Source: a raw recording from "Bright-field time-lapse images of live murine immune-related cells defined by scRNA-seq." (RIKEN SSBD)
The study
The depositors filmed single live mouse cells in bright field, then isolated each with an automated cell picker and profiled it by single-cell RNA sequencing, which gave its type. One set covers three cell lines (T cell, leukemia, hematopoietic progenitor); the other covers primary blood CD4+ T, CD8+ T and B cells.

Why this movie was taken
It is one of many recordings collected to pair a cell's label-free appearance with its sequenced type, and was not chosen for any event. This cell was typed as the leukemia line; the lines were imaged as a mixture (inferred from the file name). Greyscale transmitted light, one focal plane, Nikon Ti2-E, 20x; brightness is optical contrast and depends on focus, not a reporter. 30 frames, 1 min apart, 0 to 29 min. The field is 32 x 32 µm, enlarged 4x to 0.08 µm per pixel, with fixed contrast. The crop appears re-centred on the cell (inferred), so travel cannot be read and neighbours or debris may shift. Any other cell in view is of unknown type. No treatment is recorded; medium, temperature and substrate are unknown. No structure is labelled.

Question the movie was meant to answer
What do the cell's outline, surface and internal texture look like, and do they change over 29 min?

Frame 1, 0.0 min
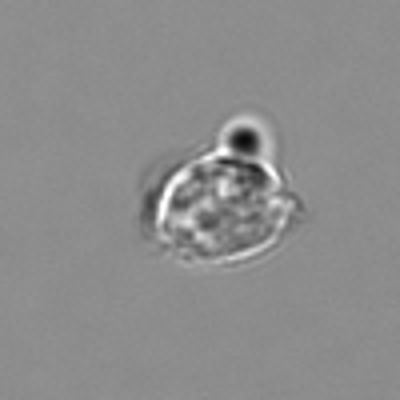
The subject is a single mouse leukemia-line cell, identified by its RNA after filming. In blood-lineage cells generally, a large nucleus fills much of the body, surrounded by a thin layer of cytoplasm with mitochondria and vesicles. An actin-myosin cortex under the membrane sets the outline: cortical tension rounds the cell, local actin assembly pushes out ruffles, and membrane that detaches from the cortex swells into blebs. With no recorded treatment, the movie tests how much shape, surface and interior change spontaneously over half an hour.

At the start the cell is a compact oval of about 11 by 9 µm, and its nearly continuous, smoothly curved edge suggests that the membrane is largely intact and the cortex under tension. That smoothness breaks at one end, where a small angular projection may be a short ruffle or bleb, and at the opposite lower flank, where the edge is irregular. The interior is coarsely mottled, consistent with crowded organelles and chromatin, but no nuclear boundary can be traced.

A round body with a core of about 2 µm sits against the upper margin. It could be a bleb, a shed vesicle or apoptotic fragment, or adhering debris; its strong contrast may partly reflect a different focal height. Whether it stays attached and changes with the cell should help separate these.

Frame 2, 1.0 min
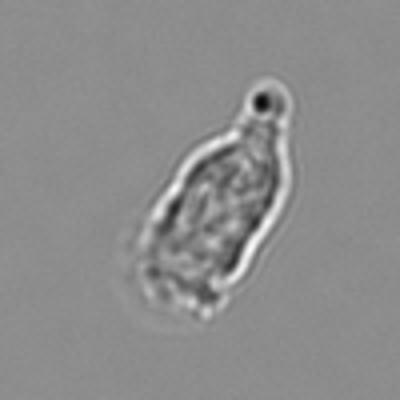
The cell has polarised and started to crawl within a minute, stretching from a compact oval to a bottle shape about 20 µm long, including the terminal knob, and about 8 µm wide. The two ends differ. One narrows to a neck and knob bounded by a continuous, smooth edge; the other is broad and ragged, with small projections and a faint fringe beyond them. Judged against the fixed grain of the background, the body has moved about 7 µm toward the ragged end while the knob has followed by only about 3 µm. The ragged end is therefore the front and the knob lies at the rear.

This is the behaviour of an amoeboid leukocyte, in which actin assembly pushes out ruffles at the front while myosin contraction squeezes the sides and gathers the rear into a uropod; neither protein is labelled here. The lagging knob explains the new neck, which was drawn out as the body pulled ahead.

The round body now sits at the tip of the neck within a shared outline, which weakens the loose-debris reading. It may be a uropod tip holding dense contents, or a bleb or adherent particle towed there.

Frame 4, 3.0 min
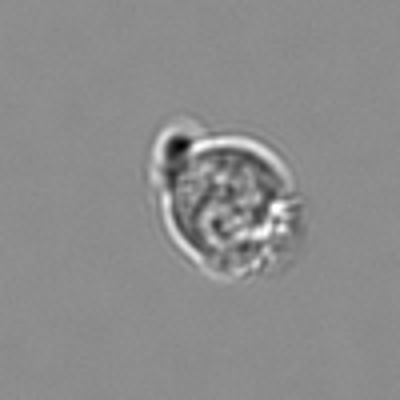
The cell turns as it crawls, growing a second front and then pulling itself together. At 2 min a broad lobe about 5 µm long pushes out of one flank near the knob, with a sharp notch between it and the old front, which is still ragged but fainter. By 3 min the lobe and neck are gone, and the body is a compact 10-11 µm round with one ridged, ruffled side roughly opposite the knob. The body advances about 4.6 µm in each minute, its path bending by roughly 40-60° toward the lobe's side, and the knob-to-front axis turns about 70° the same way.

In other amoeboid cells, actin-driven fronts compete until one dominates, while myosin contraction draws in the rest. That probably happened here, although the fronts may have merged. The smaller outline more likely means a thicker cell than lost volume.

The knob moves faster than the body, about 7 µm per minute, so the neck closes because the rear catches up. It stays attached throughout, which supports a uropod or a firmly bound particle. A curved band in the interior may be a nuclear edge or a surface fold.

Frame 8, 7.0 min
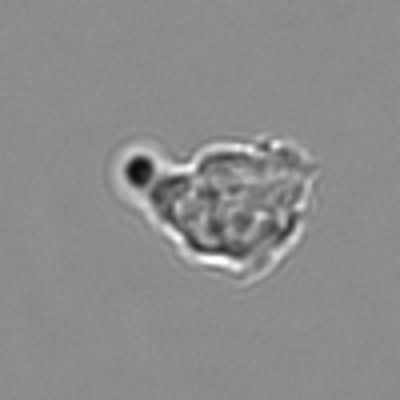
The cell crawls steadily, about 27 µm in 4 min along a nearly straight path, while repeatedly rebuilding its front. By 4 min the ruffled side has spread into a thin, ragged sheet about 5 µm long, opposite a newly drawn-out neck. At 5 min the front points more to one side and ends in spikes, perhaps actin-rich ribs or fibres left by retracting membrane, while a lobe bulges beside the neck. By 6 min only a small tuft remains on a smooth oval, and at 7 min the front is broad again, with ruffles on the other side. The front swings by some 65° between 5 and 7 min, yet the heading stays within about 30° of its mean and speed peaks at about 10 µm per minute, so these turns steer a persistent run rather than an undirected search.

Local actin assembly, with myosin contraction closing failed fronts, would probably explain this. The rear advances in fits: the knob barely moves as the neck is drawn out at 4 min, then covers 5-11 µm in each later minute, as if it sticks and lets go. Its core stays near 2 µm, arguing against a short-lived bleb; a uropod tip or a particle towed there remains possible. The curved interior band did not persist, making a transient fold more likely.

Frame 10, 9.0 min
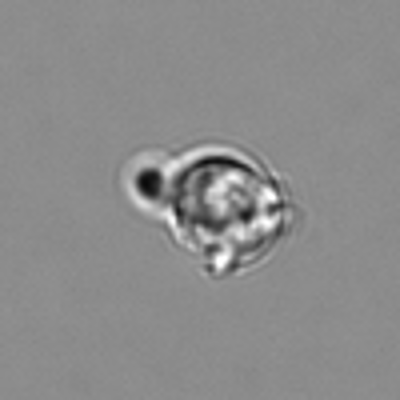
The cell slows and compacts, withdrawing its broad front and then closing its neck, with little change of heading. Its speed falls from about 10 to 3-4 µm per minute. By 8 min the ruffled sheet has gone and the body is a smooth round about 10 µm across, with only a faint tuft at the front flank and the neck still drawn out. By 9 min the neck has nearly closed, bringing the knob from about 8 to 6 µm from the body's centre; in that minute the knob moves nearly 6 µm and the body less than 4 µm, so the rear catches up with the body. Front actin assembly probably stalled first, letting cortical myosin tension round the cell and shorten the rear.

The compact body now refracts light more strongly, fitting a thicker or partly detached cell, although a focus shift could add to this. Small folds and a knobbly tuft on the front and flank may be slack membrane gathered by retraction, or new ruffles.

The knob keeps its roughly 2 µm core and its place at the rear while the neck shortens, so it is firmly tethered, but this still cannot separate a uropod tip from a bound particle.

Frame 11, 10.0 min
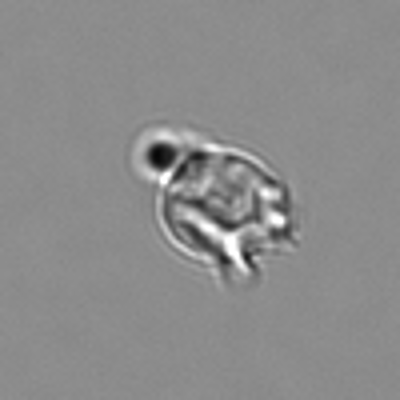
The cell ends its brief rounding by pushing out again on the front side and along one flank, while the neck is completely drawn in. The tuft seen at 9 min has become a forked ridge about 8 µm long that crosses the body and reaches past its edge. It sets off a smooth, texture-poor lobe on the flank from the mottled main body. Ruffles and short spikes have returned beside it. Renewed actin assembly probably drives the ragged side, with the ridge a membrane fold. The smooth lobe could be a bleb or a sheet curling over the cell; a slight roll or focus change may add to the contrast.

The knob is no nearer the body's centre, about 6.5 µm away, but has swung roughly 20° around it. Its core stays near 2 µm and now looks rounder, and a distinct cell edge runs between the two. This favours a bound particle or vesicle over a uropod tip, though a hidden stalk remains possible.

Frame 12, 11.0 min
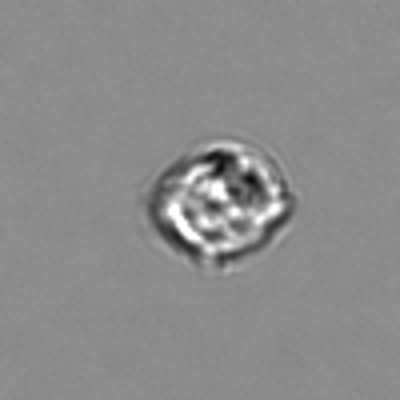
The cell reverses, sliding back over its own rear, and pulls itself into a compact body of about 11.5 by 10 µm with only blunt corners, the clearest on the former front side and on the lower margin. The forked ridge, smooth flank lobe and spikes are gone. The body has moved about 4.6 µm back toward the place where the knob lay, against its previous heading. Cortical myosin tension probably overtook actin-driven protrusion, as at 9 min, and drew the body onto its rear. Its edge contrast has reversed, now dark outside a bright inner band, so a height or focus change contributes, and the bright interior spots need not be new vesicles.

The knob no longer projects from the margin, for the first time in the movie. A dark patch inside the upper margin lies within about 2 µm of the knob's previous place on the dish, so the knob is probably still there, overlapped by the body, rather than lost. The patch lacks a clear round core, so uptake into the cell cannot be ruled out from one plane. No second cell is in view and the body has shifted by less than half its width, so a tracking switch is very unlikely.

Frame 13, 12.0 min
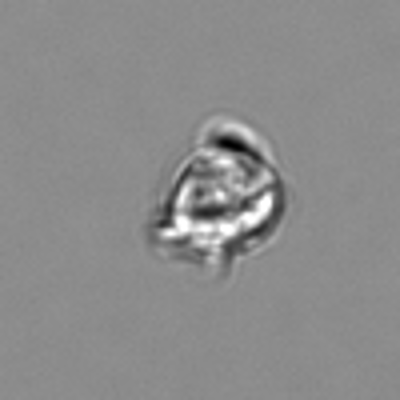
The cell breaks its rounded state by pushing out along one side while its rear stays where it was, so the compact body at 11 min was a pause, not a lasting rounding. Along the lower margin, where one blunt corner sat, it now has a ragged fringe with a short spike at the flank and another about 2 µm long below, probably renewed actin-driven ruffling. The body moves about 2 µm toward this ragged side, away from the knob's place.

On the opposite side a smooth, texture-poor cap about 6 µm wide and 2-3 µm high stands outside the main body's edge, with a dark band beneath it. The band lies within about 2 µm of the dark patch of 11 min and of the knob's place at 10 min. The cap is therefore probably the knob and the membrane around it, emerging as the body slides off, rather than a new bleb. The band is elongated and still lacks a round core, which overlap by the body could explain. An oblique interior line is probably a surface fold.

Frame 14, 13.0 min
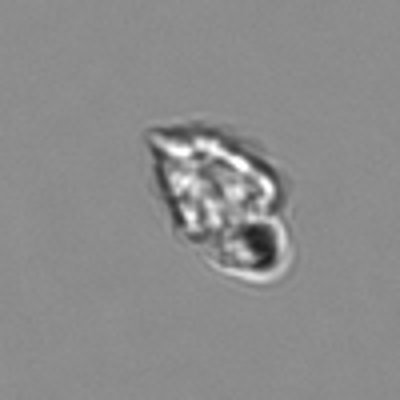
The cell crosses over its own rear and leaves on the other side, drawing out within a minute from a rounded body into a wedge about 16 µm long and 9 µm wide. The body moves about 8 µm, roughly toward the end that tapers to a sharp corner, so that corner is probably the new front or a stretched adhesion. The other end carries a smooth, rounded lobe about 5-6 µm across, set off by a notch. The ragged fringe and both spikes are gone.

The lobe's dark pocket, about 3 µm wide, lies within 1 µm of the dark band of 12 min on the dish. It is therefore almost certainly the knob, which has hardly moved since 10 min while the body slid onto it and past it. The lobe appears about 130° further around the body than the old cap because the body changed sides, so rolling is not needed. A rear held to the dish, with myosin contraction shifting the body about it, would explain this.

The lobe also contains granular material, so the knob has membrane and cytoplasm around it, or overlapping it. Its core looks larger and less round than before, which overlap or height could cause.

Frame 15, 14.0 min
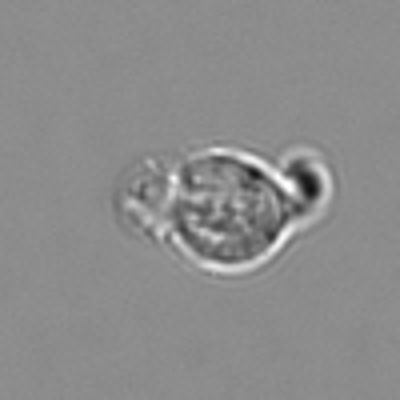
The cell swings about its held rear and restores its earlier polarity, with a ruffled front opposite a smooth, tapered rear. From the wedge at 13 min it has become an almost round body about 9-10 µm across, with a thin, ragged sheet about 5 µm long at one end and a hooked knob at the other. The body has moved about 7 µm while the knob has moved less than 1 µm, so the cell has pivoted by about 70° around it. Local actin assembly probably spreads the sheet on the new side while cortical myosin tension rounds the body. The body's edge contrast has also reversed, so the cell has probably changed height as well.

The knob again shows a compact dark core of 2-3 µm, about 6.5 µm from the body's centre. Its fixed place identifies the lobe at 13 min as the same knob-bearing rear, not a new bleb. Staying put under a body that moves this fast means that it is anchored, either as a uropod adhering to the dish or as a particle stuck to both dish and cell. The cell's outline continues around the knob's lower side, favouring a uropod or membrane-wrapped particle, although overlap could mimic this.

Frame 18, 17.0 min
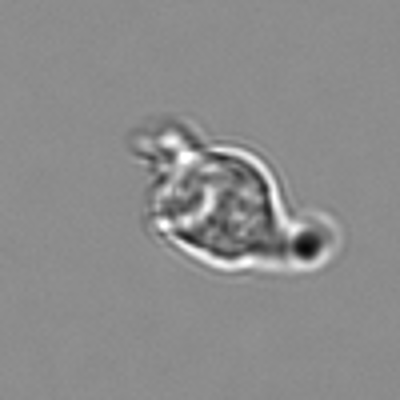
The cell works against its held rear for two minutes and then pulls it free. At 15 min the front sheet has narrowed to a folded ridge, and the body has edged forward about 2 µm, drawing out the neck. By 16 min a thin, round-edged veil about 6 µm wide extends from the upper flank, beside a spike, and the body has swung back and to the side by nearly 3 µm, shortening the neck. Through both minutes the knob moves less than 1 µm. By 17 min a dense, forked tuft replaces the veil, the body has advanced about 8.6 µm toward it, and the knob has followed by nearly 7 µm. The veil was probably an actin-driven sheet that folded back or retracted, although its smooth edge also allows a shallow bleb.

Front and rear turn about 40° around the cell in the same sense, because the body swings about the knob and then pulls away in a new direction. In migrating T cells, Rho signalling is needed to detach the rear (PMC2808253); a similar release may have happened here.

The knob keeps its 2 µm core, with the cell's outline running around it. This further favours a uropod or membrane-wrapped particle. The curved interior band near the tuft is probably another surface fold.

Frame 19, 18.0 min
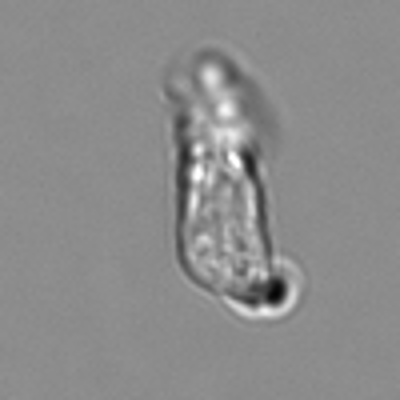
The cell stretches from a rounded body with a drawn-out neck into a column about 21 µm long and 7 µm wide, keeping the same polarity while its rear is held again. Its forked tuft has given way to a broader front of two blunt lobes with a faint veil along one flank, while the neck has been absorbed and the knob sits on a corner of the blunt rear. The body's centre moves about 7 µm, partly sideways, and the knob only about 1 µm, so the length comes from a front advancing away from a nearly fixed rear. Actin-driven extension at the front, with myosin squeezing the nearly straight sides, would probably explain this.

The front is blurred and the flanks' edge contrast has reversed, but the rear keeps its earlier contrast. The cell is therefore probably tilted, with its front at another height, so some of the slimming may be a changed pose.

The knob-to-front axis has turned roughly 35-40°, a pivot about the knob. The knob's core remains near 2 µm and firmly attached, without settling uropod versus towed particle. The curved interior band has gone, supporting a transient fold.

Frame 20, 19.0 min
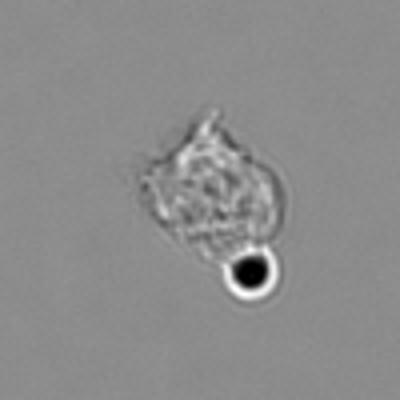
The cell ends its stretch by contracting along its length toward its rear, keeping the same polarity. Within a minute the 21 µm column has shortened to about 15.5 µm, knob included, and widened from 7 to about 11.5 µm. The two blunt front lobes and veil have gone, leaving a tented tip with a short spike, concave shoulders and a small ragged corner on one flank. The front has recoiled by about 8 µm while the knob has moved only about 2 µm, so the stretch failed to pull the rear free and the body was drawn back toward it. Myosin contraction probably did this while adhesions held the tented points, although the spike could be new actin-driven growth. The knob-to-front axis hardly changes, so this is shortening rather than turning, perhaps with the raised front settling.

The body's faint edges and sharper mottling suggest it lies near focus, so flattening cannot be inferred.

The knob stays at the rear but now appears as a sharply bounded sphere, its core apparently 2.5-3 µm; focus may explain the enlargement. Its bright rim looks like its own refraction, so the earlier "outline around the knob" is weaker evidence for membrane wrapping or a uropod. An attached dense particle or vesicle now seems likelier.

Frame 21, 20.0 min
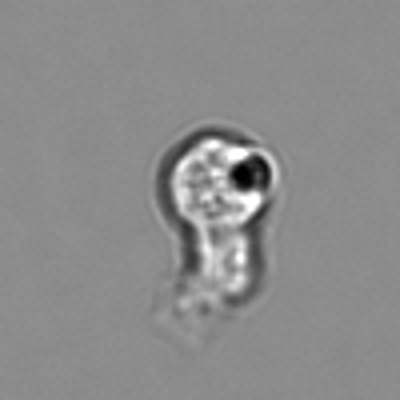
The cell reverses across its held rear, its body moving about 8 µm from one side of the knob toward the other while the knob stays within 1 µm of its place. It now has a rounded, mottled head about 9 µm across lying over the knob and, pointing the new way, a stalk 5-6 µm wide that ends in a faint, ragged veil. The tented tip and concave shoulders are gone. Actin assembly probably spreads the veil on the former rear side while cortical myosin tension rounds the head and squeezes cytoplasm into the stalk. The knob-to-veil axis has swung about 145° since 19 min, the largest turn so far, by the body passing over its anchored rear as at 11-13 min. The strong edge contrast of the head beside the faint veil suggests that the head is raised or thicker, although focus adds to this.

The knob now lies within the head's margin, only 2-3 µm from its centre. Since it has hardly moved on the dish, the body has come to overlap it, though one plane cannot exclude partial enclosure. Its dark area is now uneven, a 2 µm core beside a paler crescent, so a vesicle or overlapping membrane remains as plausible as a solid particle.

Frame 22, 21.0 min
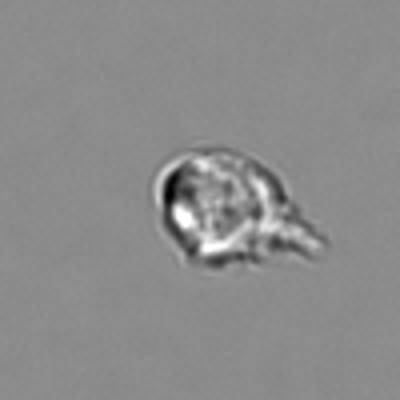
The cell withdraws its stalk and veil and moves off its held rear in yet another direction. It gathers into a rounded body about 10 µm across, leaving one tapered, streaked projection about 4 µm long, which points about 80° away from the stalk at 20 min. The body has travelled about 6 µm, broadly toward the side with this projection, so it is probably a new actin-driven front, although it could be the old stalk being drawn in as the body swings. Its lengthwise streaks fit a pleated, narrowing membrane, and the oblique bands in the lower body are probably folds too. The body's weaker edge contrast suggests a change in height or focus.

The knob's round core has disappeared again, as at 11 min. A dark crescent about 3 µm long with a bright outer rim now lies at the margin opposite the projection. It lies within 1 µm of the knob's place at 20 min, so it is probably the knob, still anchored and partly covered by the body. The knob appears to have moved about 145° around the body only because the body crossed it; rolling is not needed, and with no other cell in view a tracking switch is very unlikely.

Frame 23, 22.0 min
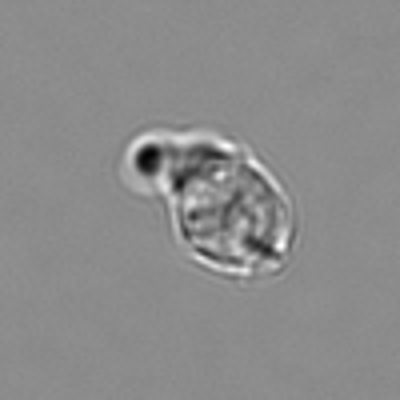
The cell pulls away from its rear and draws out a neck again, restoring its axis without yet building a new ruffled front. The body has moved about 6 µm away from the knob's side, and the knob has followed by about 3.5 µm, so the tether lengthens as the rear lags. The body is now a smooth oval about 9-10 µm wide, joined to the knob by a broad shoulder. A dark streak about 3 µm long lies inside the blunt opposite end, probably membrane folded as the projection of 21 min collapsed. Myosin contraction could both retract that projection and squeeze the rear forward, although the reversed edge contrast suggests that tilt or focus contributes.

The knob's round 2 µm core reappears about 7-8 µm from the body's centre, in almost the same direction as the crescent seen at 21 min. That crescent was therefore the knob, partly covered by the body. Its return rules out lasting uptake or loss, and fits a body sliding off a slow-moving rear rather than a rolling cell. The shared outline keeps both a uropod tip and an attached particle possible.

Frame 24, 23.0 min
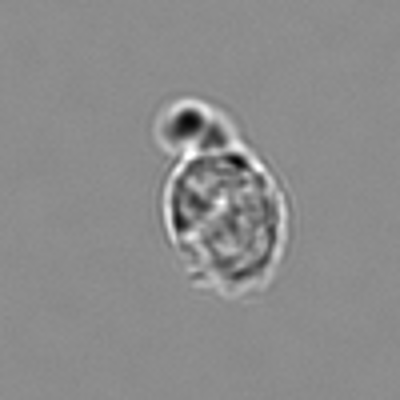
The cell swings about its held rear and begins rebuilding its front opposite the knob, completing the polarity it had only half restored at 22 min. The blunt end has lost its dark streak and now carries a thin, scalloped fringe 1-2 µm deep, with a small streaked tuft on the adjoining flank. Local actin assembly probably drives this ruffling, while cortical tension keeps the sides smooth and the body oval, about 11 by 9.5 µm.

The broad shoulder has narrowed into a short, tapered neck, probably squeezed by myosin contraction. The neck holds a smooth, triangular pocket about 2 µm wide, separated from the mottled body by a distinct edge. Coarse organelles may be excluded from it, or it may lie at another height.

The knob-to-body axis turns about 40° with the knob still about 8 µm from the body's centre. The body moves about 4.5 µm and the knob little more than 1 µm, so this is a pivot about the rear rather than a rear following the new front. The knob's 2 µm core now has a paler extension, as at 20 min, so it is probably not a uniform solid bead; tilt could add to this.

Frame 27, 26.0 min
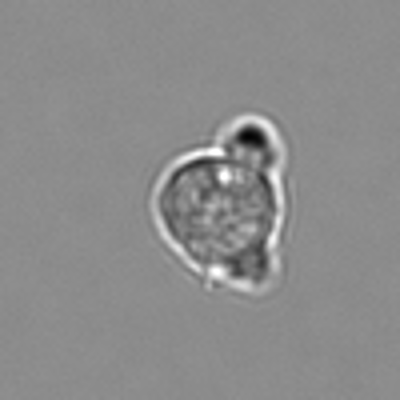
The cell frees its rear and resumes crawling, running one full protrusion-and-retraction cycle as it goes. At 24 min it is nearly stationary: the fringe and tuft have gone, leaving a body about 9-10 µm across with one blunt corner. By 25 min it has become a cone about 15 µm long, with a ragged front about 11 µm wide opposite the knob and its neck filled by mottled contents. Actin assembly probably spread this front; its blur suggests that it lies at another height. The body advances about 5 µm that way and the knob, almost still for the minute before, now follows by 4 µm. By 26 min the front has collapsed to a smooth lobe about 3 µm wide and a short spike, probably through myosin contraction, yet the body still gains about 4 µm and the knob nearly 6 µm, closing up the rear.

The knob-to-body axis turns about 40° over the last minute. A distinct round edge now separates the mottled body from both the lobe and the neck; it could be a nuclear boundary or a cortical fold. The knob stays attached, its dark cap joined to the body by a paler, textured base, which again argues against a uniform bead and favours a membrane-bound stalk, although overlap could mimic one.

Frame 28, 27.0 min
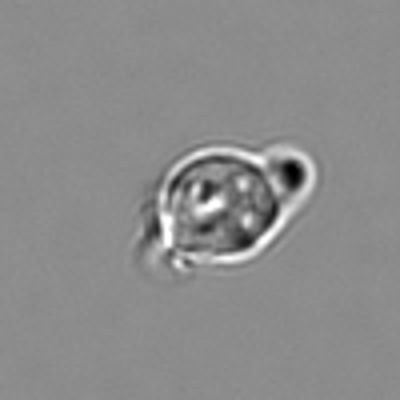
The cell crawls fast again, about 9 µm in this minute, withdrawing its smooth lobe and starting a new front on the side toward which it moves. The body is now a rounded oval about 9-9.5 µm across, and a faint, ragged veil reaches 2-3 µm beyond it opposite the knob, with a small tuft beside it where the lower margin begins. Local actin assembly probably spreads the veil while cortical tension rounds the body. The veil's blur suggests it lies at another height. The knob travels about 10 µm, so the rear is no longer held and keeps up with the body.

The knob turns about 40° around the body, but the protruding side shifts by more, some 50-90° depending on which part of the 26 min front is taken, in the same sense. A rigid pivot alone does not explain this, so the front was probably replaced as well as carried round.

The interior has changed from fine mottling to a few coarse bright and dark patches, including a bar about 2 µm long; surface folds or a focus shift are likelier than new organelles. The distinct round edge persists on the knob side but elsewhere follows the body's outline, weakening the nuclear reading. The knob's core looks rounder again, still joined by a paler base, so stalk and overlap both remain possible.

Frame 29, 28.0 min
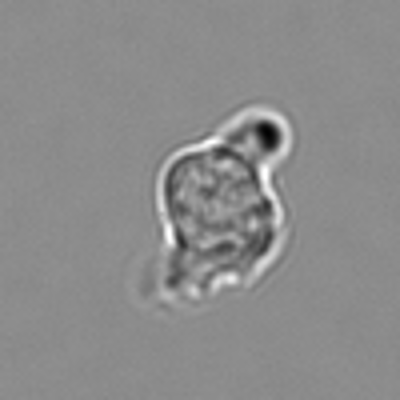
The cell turns the faint veil of 27 min into a broad front and keeps crawling, its body advancing about 7.5 µm with the front in the leading half. Head to knob, it now spans about 18 µm. The front is about 9 µm wide, with scalloped, folded ridges at its edge and a thin blurred veil still beyond one corner. Local actin assembly probably spreads the front, with mottled cytoplasm filling in behind it, while cortical tension keeps one flank smooth and the other indents just below the knob. Unlike the fringe of 23 min, this front has grown rather than collapsed within a minute.

The knob advances only about 4 µm, so the rear lags and the cell lengthens. The knob turns about 35° around the body, the front somewhat less, in the same sense. Because both ends also move forward, this is a turn made while travelling, not a pivot about an anchored rear.

The coarse bar and bright patches have given way to fine mottling, supporting folds or focus rather than new organelles. The knob keeps its round 2 µm core, but its neck is now a broad, textured shoulder about 4-5 µm across within the shared outline. This favours a membrane-bound rear carrying a dense body, although overlap remains possible.

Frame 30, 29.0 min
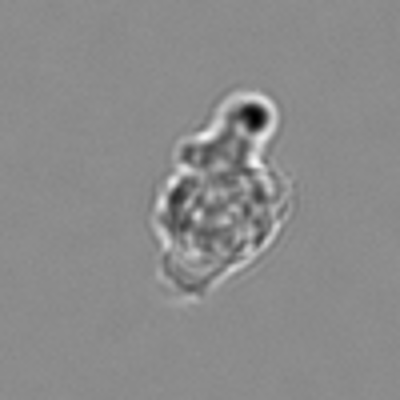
The cell keeps crawling along its axis, about 9 µm in this minute, while reshaping both ends. Scalloped ridges and the corner veil have given way to a smooth-edged, texture-poor wedge ending in a blunt tip, and a thin veil now edges one flank. Front actin assembly probably weakened or shifted toward that flank, although travel has not slowed. Overall length changes little, about 17-18 µm. The knob moves forward by nearly 9 µm as well, staying a little over 7 µm from the body's centre and shifting only about 10° around it, so the rear is freely carried along. The narrower neck therefore reflects reshaping of the rear, perhaps by myosin squeezing, not a held rear.

The neck is textured and 3-4 µm wide, with a small side bulge at its base, and runs continuously into the knob. This supports a membrane-bound rear carrying a dense body, though its identity stays open. Coarser mottling and weaker body edges probably reflect height or focus.

Over 29 min the cell has ended about 69 µm from its start, and its outline and surface have changed repeatedly, with no lasting rounding or visible break-up; internal changes are harder to separate from folds and focus.

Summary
This leukemia-line cell crawls like an amoeboid leukocyte, repeatedly building and withdrawing fronts while a dense knob trails at its rear. Although the crop follows the cell, the fixed background grain shows its travel: about 160 µm of path and 69 µm net in 29 min, averaging 5.6 µm per minute. Actin assembly probably pushes out the ruffles and veils, while cortical myosin rounds the body and shapes the neck; neither protein was labelled.

The cell polarises to about 20 µm long (1 min) and crawls about 42 µm by 9 min, slowing as it compacts. From about 10 to 24 min the rear is mostly held to the dish. The body crosses over the knob (11-13 min), swings about it (14-16 min), drags it briefly (17 min), stretches to about 21 µm (18 min), recoils (19 min), crosses the knob again (20-21 min) and pivots (23 min), with little net progress. The knob's apparent disappearances at 11 and 21 min are overlaps by the body, not loss or rolling. The rear then frees itself, and the cell crawls about 32 µm from 24 to 29 min. Its most compact states last only a minute or two.

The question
The movie answers this partly. Outline and surface are answered clearly: the outline alternates between compact ovals (0, 11 min), rear-tailed shapes (17, 22, 29 min) and elongated forms (1, 18 min). The surface is smooth along the flanks and rear but ruffled, folded or spiked at changing fronts (10, 17, 28 min). Internal texture is answered weakly. It is granular to coarsely mottled throughout, with passing bands and bars (10, 17, 27 min) that are probably folds or focus effects, so lasting organelle change is not shown and no nucleus can be identified. One unlabelled cell cannot show which features mark the leukemia type; two other cells of this line, filmed the same way, stayed within about 15 µm of their start.

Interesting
1. The rear sticks and slips. The knob moved less than 1 µm per minute from 12 to 16 min and from 19 to 21 min while the body moved up to 8 µm around it, then it was released and kept pace. I am confident that it was held, but not of how: uropod adhesion or a particle stuck to the dish would both fit. In T cells, Rho signalling is needed to detach the rear (PMC2808253). Integrin blocking, ROCK inhibition and adhesion imaging would test this.

2. The knob keeps a core of about 2 µm in most frames, sometimes on a textured neck (29 min). It could be a uropod holding dense contents, or a bound particle or apoptotic fragment. Another cell of this line has a dark-tipped tail opposite a ruffled front, which mildly supports a uropod. Membrane dye, annexin V and z-stacks would help separate these.

3. In most minutes the body ends up displaced away from the knob, which marks the knob as the rear. A passively towed particle would also trail, so the knob need not direct where fronts form. Actin and myosin reporters at seconds per frame would show which end changes first.

